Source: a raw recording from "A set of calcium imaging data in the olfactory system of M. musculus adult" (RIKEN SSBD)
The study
In vivo two-photon GCaMP imaging (Olympus FV1000) of the adult mouse olfactory system, comparing activity during nasal airflow (natural breathing, artificial sniffing or continuous flow) and during odors at several dilutions.

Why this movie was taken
One recording of many, not selected for its content and possibly uneventful. It shows the olfactory bulb, with mitral/tufted cells (dendrites in glomeruli, inferred). File labels suggest valeraldehyde 1:10000 under continuous airflow instead of sniff pulses; the odor itself may be pulsed. A companion recording uses periodic airflow. GCaMP (variant not recorded) brightens as calcium rises. Both panels show the same 509 x 24 µm strip, 0.66 µm per pixel. Top: gray fluorescence, fixed contrast, lightly smoothed. Bottom: dF/F against the 41-46 s mean, blurred 4 µm: black no change, red +30%, yellow +80%, white +150% or more, blue -25%, cyan -50%. The 188 frames, 0.106 s apart, are each the mean of 3 scans and cover 41.0-60.8 s of a 315 s recording. Stimulus times are not recorded; the first of six presentations is inferred at about 48 s from other sampled trials. There is no motion or bleaching correction, so drift can mimic signal change, and detector offset is not subtracted.

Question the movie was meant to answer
Does fluorescence in this strip change around the inferred odor time under continuous airflow, and if so where, when and in which direction?

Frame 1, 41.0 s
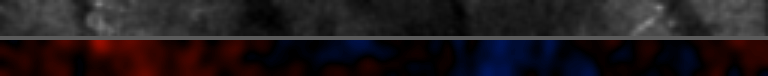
The strip crosses the input layer of the olfactory bulb, where sensory axons carrying the same odorant receptor converge on one glomerulus and release glutamate onto the apical dendrites of mitral and tufted cells. Those cells, presumably the ones carrying GCaMP here, pass the signal to cortex, while periglomerular and other local interneurons restrain both axon terminals and dendrites. A 509 µm line could span several mouse glomeruli, so neighbouring stretches may be tuned to different odors. The paler, finely textured stretches toward both ends are probably dendrite-rich neuropil, with a thin oblique process standing out in one; the darker gaps could be glomerular borders or blood vessels.

In other work, sniffing packages odor and airflow into rhythmic bursts, partly because sensory neurons also respond to mechanical pressure. Steady flow removes that pulsing, so the test is whether dilute valeraldehyde alone raises or suppresses calcium here.

The tissue is in its pre-odor state, about 7 s before the inferred presentation. One end sits modestly above its own 41–46 s average and part of the middle slightly below. That could be ongoing spontaneous or airflow-driven activity, but noise or slight tissue movement would look the same in one frame, and no odor response can be read from it.

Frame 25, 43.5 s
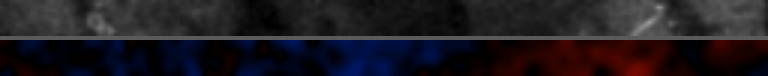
The bulb is still before the odor, but one stretch already gives a burst of its own. The dendrites at the far end, beyond the dark gap past the oblique process, rise by about 26% on average at 41.2 s, over 50% in places, and are near baseline by 41.4 s, while no other stretch follows. Fine streaks brighten within them, which suits brief firing in the processes of one glomerulus, although a local focus shift could contribute.

Elsewhere calcium flickers by only about 3–5% with no lasting rise or fall. The stretch beside the oblique process goes from slightly low at 41.0 s to about 6% high at 43.5 s, but it changes sign repeatedly in between, so this is not a trend.

At times a block roughly 100 µm long, about one glomerulus, shifts together and stops near the darker gaps, while another block shifts the opposite way. That weakens pure detector noise as the explanation. In other work, pre-stimulus calcium is also better synchronized among juxtaglomerular cells of one glomerulus than across glomeruli [PMC6397951].

The ring-shaped, roughly 12 µm profile near one gap is probably a juxtaglomerular cell body, possibly an external tufted cell, with GCaMP excluded from its nucleus. It holds its position, so sideways drift is small.

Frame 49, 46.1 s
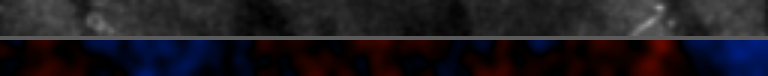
The bulb is still in its pre-odor state. Calcium fluctuates weakly under steady airflow, with no response building about 2 s before the inferred presentation.

The neuropil beside the oblique process rises in several short steps of about 5–7%, at 43.5, 44.0 and 44.9 s, dips by about 5% at 44.3 and 44.6 s, stays slightly low from 45.6 to 45.9 s and is just above its average again by 46.1 s. The raised stretch at 44.0 s spans roughly 125 µm and ends close to a darker gap on each side, which supports the idea that each block is a glomerulus or a small group of them. The stretch beside the ring-shaped cell behaves differently: it is up by about 5–7% at 44.2 s and from 45.2 to 45.5 s, and slightly low at 46.1 s. Separate timing argues against one shared rhythm or a uniform focus shift, and would fit each glomerulus having its own spontaneous input and local inhibition. However, each rise lasts only two or three frames, and the oblique process fades as its block dips and sharpens as it recovers, so local movement could still contribute.

The far end is about 8% low at 46.1 s, but similar dips have come and gone before, so it is not suppression.

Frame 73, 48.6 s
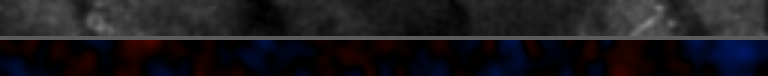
Two probable glomeruli each produce a brief calcium rise before or around the inferred odor time. At 46.8–46.9 s the neuropil from the ring-shaped cell to the next darker gap, roughly 110 µm, rises together by about 14% on average, up to about 30% in patches, having been slightly low at 46.5 s. It is back at baseline by 47.1 s and about 6% low by 47.8 s. Its limits again match anatomical borders while the neighbouring middle stretch dips slightly. At 47.9 s the far end rises by about 15%, without the ring-cell stretch, and is back at baseline by 48.1 s. Neither exceeds the far end's own burst at 41.2 s.

These could be spontaneous bursts: in other work, external tufted cells burst intrinsically and mitral cell bursts follow them within a glomerulus [PMC3166066]. The falls take only 0.2–0.3 s, which a fast GCaMP could follow, but the variant is not recorded, so a brief focus shift cannot be excluded, although the ring-shaped cell stays in place.

By 48.6 s, just past the inferred onset, no block shows a sustained rise or fall. Odor may not yet have arrived, the timing may be off, or these glomeruli may be insensitive to this dilution.

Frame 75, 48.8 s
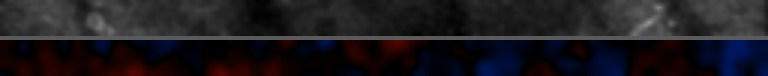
No glomerulus starts a clear odor response in this 0.2 s. The middle neuropil between two darker gaps rises slightly at 48.7 s, but the rise has already shrunk to a smaller patch by 48.8 s. Beside the oblique process, the weak rise at 48.6 s is gone in the next frame. Both are within the earlier flicker, and too brief to read as a calcium transient.

The neuropil at the far end, beyond the oblique process, is the one stretch that stays below its baseline in all three frames. If this lasts, it could mean less receptor input or more inhibition from periglomerular cells onto these dendrites. So far it is no stronger than earlier dips there that reversed, and a small focus change would look the same.

The silence says little about odor sensitivity: odor delivery, receptor transduction and GCaMP's own rise could together take longer than this interval, and the onset time is only inferred.

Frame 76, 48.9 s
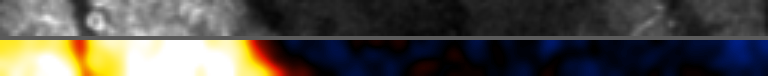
The bulb answers abruptly: between one frame and the next, mitral/tufted dendrites on both sides of the narrow gap go from near baseline to a calcium rise of roughly 140% beyond the gap and 165% on the side with the ring-shaped cell. About 0.9 s after the inferred onset, this fits a valeraldehyde response, so steady airflow does not prevent a sharp onset. In the companion recording under periodic airflow the same two stretches switch on within about 0.1 s of this time, which makes a chance spontaneous burst unlikely. The speed suggests synchronized firing, probably a receptor-axon volley amplified by external tufted cells and dendritic coupling.

The neuropil texture brightens in place and the ring-shaped cell stays put with its rim brighter, so movement is an unlikely cause. Activity stops at the wide dark gap; beyond it, tissue is near or slightly below baseline, too weakly in one frame to show lateral inhibition.

The active stretch is at least 165 µm long and runs off the end of the strip, about twice the median effective diameter of a mouse glomerulus, 78 µm [PMC12686850]. The narrow gap may therefore be a border between two co-responsive glomeruli, although a vessel across one large, elongated glomerulus is also possible.

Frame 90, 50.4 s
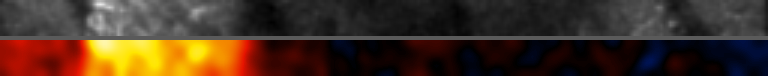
The responding dendrites stay active for about a second, but in surges rather than at a plateau, and then shut down quickly. Calcium peaks near +275% beyond the narrow gap and +305% beside the ring-shaped cell by about 49.2 s, eases at 49.5 s (to about half its peak beyond the gap), returns almost to its peak by 49.7 s and is still high at 49.9 s. Renewed synchronized bursting could explain the second surge; under periodic airflow surges follow the 0.6 s sniffs, so residual breathing-locked input is possible, but two peaks do not establish a rhythm.

Between 49.9 and 50.2 s calcium drops steeply, probably through falling receptor drive, local inhibition or both. By 50.4 s the stretch beyond the narrow gap is at about +23%, a twelfth of its peak, while the ring-cell side holds about +80%, a quarter. The companion shows the same order, which favours two co-responsive glomeruli or separate subcompartments. The short process beside the ring-shaped cell is slower still, at about +137%.

Across the wide dark gap, the middle neuropil averages about 5% below baseline throughout the surges, beyond any pre-odor dip of that length. The companion's falls by about 18%, so lateral inhibition is likely, though a blood-volume change would also dim it. The oblique process loses about 40% of its contrast, through inhibition or a focus shift.

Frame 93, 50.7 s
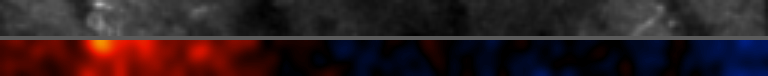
The responding dendrites are now switching off: calcium falls smoothly, with no third surge, from about +80% to about +20% in 0.3 s on the side with the ring-shaped cell. This fits firing that has largely stopped, leaving pumps and buffers to clear calcium and GCaMP to release it. Whether odor drive ended or local inhibition cut the firing cannot be told. The stretch beyond the narrow gap, already lower at 50.4 s, fades more gently, from about +23% to +11%.

The short bright process beside the ring-shaped cell lags behind. It was slightly less raised than the surrounding neuropil at the peak, yet it still holds about +64% at 50.7 s, a quarter of its peak, when the neuropil is below a tenth. Either its cell kept firing longer, or a thicker process clears calcium more slowly than fine dendrites.

Because these dendrites can lose more than half their signal in 0.3 s, the brief rise and fall beside the ring-shaped cell at 46.9 s is compatible with a real calcium burst.

The oblique process regains most of its contrast as the response ends. That is as expected if inhibition from the active dendrites were lifting, but a focus shift recovering would look the same. The far end dips weakly, by about 5–7%, at 50.6–50.7 s, no more than in its earlier flicker.

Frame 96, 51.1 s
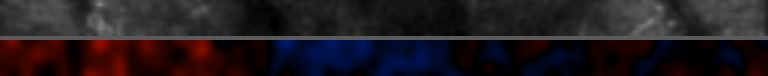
The responding dendrites are almost back at rest. Calcium on the side with the ring-shaped cell drops from about +20% to about +7% on average in 0.4 s with no new surge, as expected if firing has stopped and clearance and GCaMP unbinding continue. The stretch beyond the narrow gap fades more slowly from a lower level, so both sides now match at about +7%, and their earlier difference was transient. The short bright process is the last to settle, falling from about +64% to +19%. It now loses signal at about the same fractional rate as its surroundings, so its lag arose mainly earlier, in the shutdown; that suits firing that lasted a little longer at least as well as slow clearance.

The neuropil across the wide dark gap had recovered to baseline at 50.4–50.6 s, but from 50.9 s it is about 5% low again over a block roughly 80–100 µm long. Outlasting lateral inhibition is possible, but so are a delayed blood-volume increase absorbing light and slight focus drift, and single frames before the odor dipped as far. The companion recording shows no matching dip at this time. The far end returns to baseline, so its dip was not lasting suppression.

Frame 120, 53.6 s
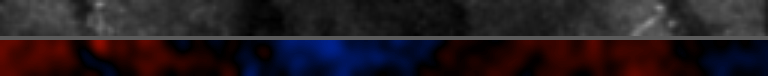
The response leaves opposite after-effects on the two sides of the narrow gap. The stretch beyond the gap stays raised, by about 9% on average from 51.5 s, with a maximum of 15–19% at 52.3–52.6 s; this exceeds its pre-odor flicker. The side with the ring-shaped cell touches about +5–9% at 52.3–52.4 s, falls about 10% below baseline at 52.9–53.1 s and is slightly raised again by 53.6 s. The companion recording also leaves the first stretch raised and the second low, so the difference is unlikely to be accidental. It favours two co-responsive glomeruli, or subcompartments with partly independent input and inhibition: residual firing in one, and adaptation or inhibition in the other.

The shared rise near 52.3 s may be a small spontaneous burst, since the short process beside the ring-shaped cell briefly brightens by about 30%. Tissue near the oblique process brightens weakly too, so a focus shift could contribute. It is far weaker than the 48.9 s response and does not look like a second odor response. The far end also rises alone by about 13% at 51.3 s and is back by 51.5 s, like its pre-odor bursts.

Across the wide dark gap, the dip comes and goes through 53.6 s but still averages about 3% below baseline.

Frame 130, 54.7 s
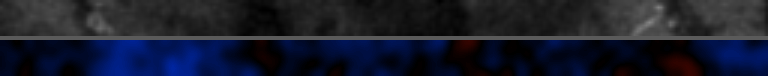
The dendrites on the side with the ring-shaped cell spend most of this interval below their pre-odor baseline, and no glomerulus responds anew. Their calcium is weakly raised at 53.6 s, about 10% low by 53.9 s, near baseline at 54.1 s and about 10–12% low again at 54.6–54.7 s. At 53.9 and 54.4 s the low stretch ends at the narrow gap, beyond which the neuropil stays near or slightly above baseline, again favouring separate glomeruli or subcompartments.

After the low at 52.8–53.2 s, this side averages about 7% low here, deeper than any one-second average before the odor. Reduced firing after the response is therefore plausible, through local inhibition or adapted receptor input, though the brief return to baseline shows it is not continuous. The non-responding neuropil across the wide dark gap also averages about 3% low, so part of the dip may not be specific to the response.

Part of the change is shared: all blocks dim at 53.8 s, and all but the far end, which sinks to about 10% low, recover by 54.1 s, while the oblique process fades and sharpens. A brief focus movement could contribute, and so could common airflow-driven input.

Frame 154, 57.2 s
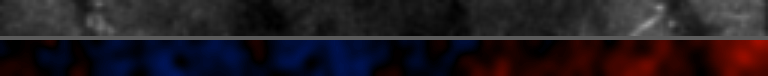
The two dendrite-rich stretches near the oblique process give weak, brief rises that look like spontaneous activity rather than a second odor response. The far end is up by about 11% at 55.0 s. The block with the oblique process rises by about 6–7% over roughly 100 µm at 55.5–55.6 s while the far end falls below baseline. At 56.8 s this reverses, with the far end up and the block slightly low, and by 57.2 s both are raised, the far end by about 12%. Their separate timing across the dark gap suggests separate glomeruli. However, fine texture sharpens at the far end, and the oblique process is crisp when its block is high, so focus shifts could contribute.

The dendrites beside the ring-shaped cell stay mostly below baseline, averaging about 7% low, though they touch baseline or slightly above at 55.2 s and nearly recover at 56.6 s. This strengthens the case for a lasting post-response dip, possibly adaptation or inhibition. But the non-responding neuropil across the wide dark gap is also about 4% low, so a slow local change in focus or blood volume fits as well. Bleaching shared by the whole strip fits less well, because the other stretches hold near their baselines.

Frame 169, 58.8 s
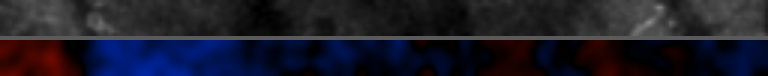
The glomeruli keep flickering independently, and the liveliest is now the dendrite-rich far end, which gives two brief calcium rises without a second odor response. It is up by about 13% at 57.2–57.3 s, back at baseline by 57.5 s, up by about 14% at 57.9 s, over 30% in places, and slightly low by 58.1–58.3 s. The block with the oblique process stays near baseline at 57.9 s, and its process is faint, so a strip-wide focus shift is unlikely. Similar rises occurred here before the odor, so small spontaneous bursts within one glomerulus fit, though local movement could still contribute. The middle neuropil, across the wide dark gap, meanwhile falls to about 10% low at 57.8 s, its deepest dip so far, and is back by 58.6 s.

The dendrites beside the ring-shaped cell are about 8% low at 57.5 s and 11–12% low at 58.8 s, while those beyond the narrow gap are raised by 4–9%. This opposite pattern, crossing zero at the gap, again suggests separate glomeruli or subcompartments, although the change is graded over some 30 µm. The low side returns to baseline at 57.7 and 58.4 s, but its average remains about 5% below baseline. Flicker of ordinary size therefore rides on a lasting dip, which the middle neuropil shares.

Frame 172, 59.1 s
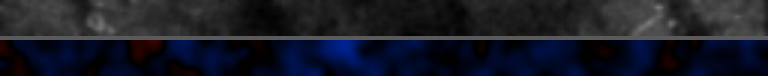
The two stretches that responded at 48.9 s lose their opposite states together. The dendrites beyond the narrow gap are about 8–10% up through 58.9 s, about 3% up in a weaker patch at 59.0 s and near baseline by 59.1 s. Over the same 0.2–0.3 s, those beside the ring-shaped cell recover from about 11% low to about 2% low, with only small raised patches. They return to near their pre-odor level rather than above it, which is a pause in the lower average they have kept since the response.

The shared timing could mean that inhibition linking the two stretches relaxed, but a small local tilt or focus shift could produce the same mirrored change. Mirroring is not their usual behaviour: earlier in the recovery the two tended to move together, so one opposite episode says little about a fixed inhibitory link. The oblique process stays visible, so a large strip-wide focus change is unlikely.

Across the wide dark gap, a patch stays about 15% low beside a small dark spot, possibly a vessel, so blood-volume change is as plausible as reduced firing. No glomerulus shows a new odor response.

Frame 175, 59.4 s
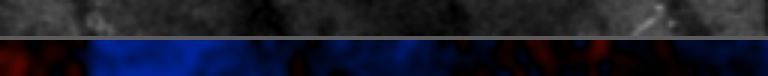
The neuropil carrying the oblique process gives a brief, weak rise, while the dendrites beside the ring-shaped cell sink below baseline again; neither looks like a new odor response. The rise is patchy at 59.2 s, fills a block roughly 125 µm long at about +8% on average by 59.3 s, over 20% in small patches, ending near a dark gap on each side, and is gone by 59.4 s. Those borders suit a shared spontaneous burst, but losing nearly all of the signal in 0.1 s is faster than the clearance at 50.4–50.7 s, so a local focus shift probably contributes.

The dip beside the ring-shaped cell deepens to about 12% by 59.4 s and stops at the narrow gap. Beyond it, the dendrites are about 6% low at 59.3 s and slightly raised only at 59.4 s. For part of this interval both sides therefore fall together, which a simple tilt does not explain, and partly independent input or inhibition could. The recovery at 59.1 s was only momentary, as expected for flicker around a lowered average.

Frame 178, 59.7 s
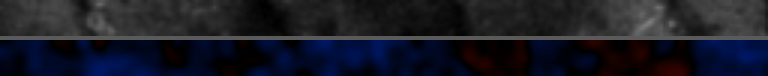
The two stretches that responded at 48.9 s again drift back towards rest, as they did at 58.8–59.1 s. The dendrites beside the ring-shaped cell recover in steps, from about 12% low at 59.4 s to about 4% low by 59.7 s, with small patches at baseline. Those beyond the narrow gap are raised by only about 5% at 59.5 s, up to about 20% in a patch, then are slightly below baseline within 0.2 s.

The recovery starts before the neighbour falls, which leaves room for partly independent input or inhibition. The change beyond the gap is no larger than ordinary pre-odor flicker, and it falls faster than calcium cleared after the odor response, so a small focus shift could account for it. This episode therefore adds little evidence for inhibition between the two stretches.

The far end dips to about 9% below baseline, within its usual range, while the oblique process's block stays near baseline with a few raised patches. No glomerulus shows a new odor response.

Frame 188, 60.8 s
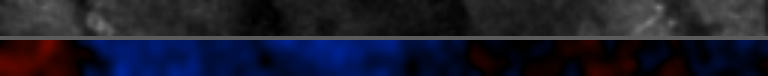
The dendrites at the far end, which did not join the 48.9 s response, give the strongest event since then: from about 7% low at 59.7 s they reach about +22% on average by 60.0 s, over 50% in places, are still about 18% up at 60.1 s and are near baseline by 60.3 s. Confinement beyond the dark gap, while the oblique process stays in place, suits a spontaneous burst in a separate glomerulus. So does recurrence: the same stretch rose at 41.2 and 47.9 s, before the odor response, and several times after it, with partly the same fine streaks brightening. However, the final fall looks faster than clearance after the odor response, so local focus movement may contribute.

The oblique process's block then rises weakly, by about 3–4% at 60.5–60.6 s. By 60.8 s the dendrites beyond the narrow gap are about 8% up, while those beside the ring-shaped cell are about 10% low, as is the non-responding neuropil across the wide dark gap. That shared dip is therefore not specific to responding dendrites.

The clear odor response remains the 48.9 s rise. Its return in the same stretches at the same time under periodic airflow makes a spontaneous burst unlikely, although a pressure pulse from odor delivery would need a blank to exclude.

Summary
In the olfactory bulb, receptor axons drive mitral/tufted dendrites within glomeruli, while local interneurons limit that drive. From 41.0 to 48.8 s, under steady airflow, the dendrites flickered by about 3–6% in blocks of roughly 100 µm that often ended at dark gaps. The far end rose alone by about 26% at 41.2 s and 15% at 47.9 s, and the stretch beside a ring-shaped probable juxtaglomerular cell by about 14% at 46.9 s.

At 48.9 s the dendrites on both sides of the narrow gap beside that cell rose together, peaking near +275% and +305% by about 49.2 s. They stayed active for about a second, easing at 49.5 s and surging again by 49.7 s. Calcium then fell steeply from 49.9 s and was near rest by 51.1 s, sooner beyond the gap than beside the ring-shaped cell. The middle stretch across the wide dark gap dipped by about 5% during the surges.

Afterwards the stretch beyond the narrow gap stayed about 9% up until 53.6 s, while the ring-cell side and the middle stretch settled about 5–7% and 4–5% low, flickering around those levels to the end. The far end kept bursting, most strongly at 60.0 s (about 22%). Focus movement may contribute to these weaker changes.

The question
Yes. Fluorescence rises strongly about 0.9 s after the inferred odor time, in the stretch with the ring-shaped cell and the one beyond its narrow gap. The 48.8 s frame is near baseline, 48.9 s shows the jump, 49.2–49.9 s the surges, and 50.4–51.1 s the decay. The texture stays in place, so movement is an unlikely cause. The companion recording under periodic airflow shows the same stretches rising within about 0.1 s of this time, so a valeraldehyde response is much likelier than a spontaneous burst. The middle stretch changes in the opposite direction, weakly here and by about 18% in the companion, which suggests lateral suppression. The oblique process's block and the far end show no comparable change, though the process itself dims. Without a blank, a pressure pulse from odor delivery cannot be excluded.

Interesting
1. The response surged twice, about half a second apart, under steady flow. This could be renewed bursting by external tufted cells or residual breathing-locked input; under periodic airflow surges follow the 0.6 s sniffs. I am confident of the dip, but not of a rhythm. Recording respiration across all six presentations, then blocking glutamate receptors locally, would test this.

2. The two responding stretches are probably two co-responsive glomeruli. Together they exceed 165 µm, they decay at different rates, and one stays raised while the other goes low, in both recordings. Confidence is moderate; the later opposite states (58.8 and 60.8 s) add little, because the two usually do not mirror each other. A z-stack with labelled receptor axons and vessels, plus a calcium-insensitive reference dye, would test it.

3. The middle stretch is dimmer during the response in both recordings. Inhibition through interglomerular short axon cells, which release GABA and dopamine [PMC7304284], could do this, but blood-volume change is an alternative. Confidence is moderate for the dip and low for cause. Blocking GABA receptors, with a vessel dye in view, would separate them.

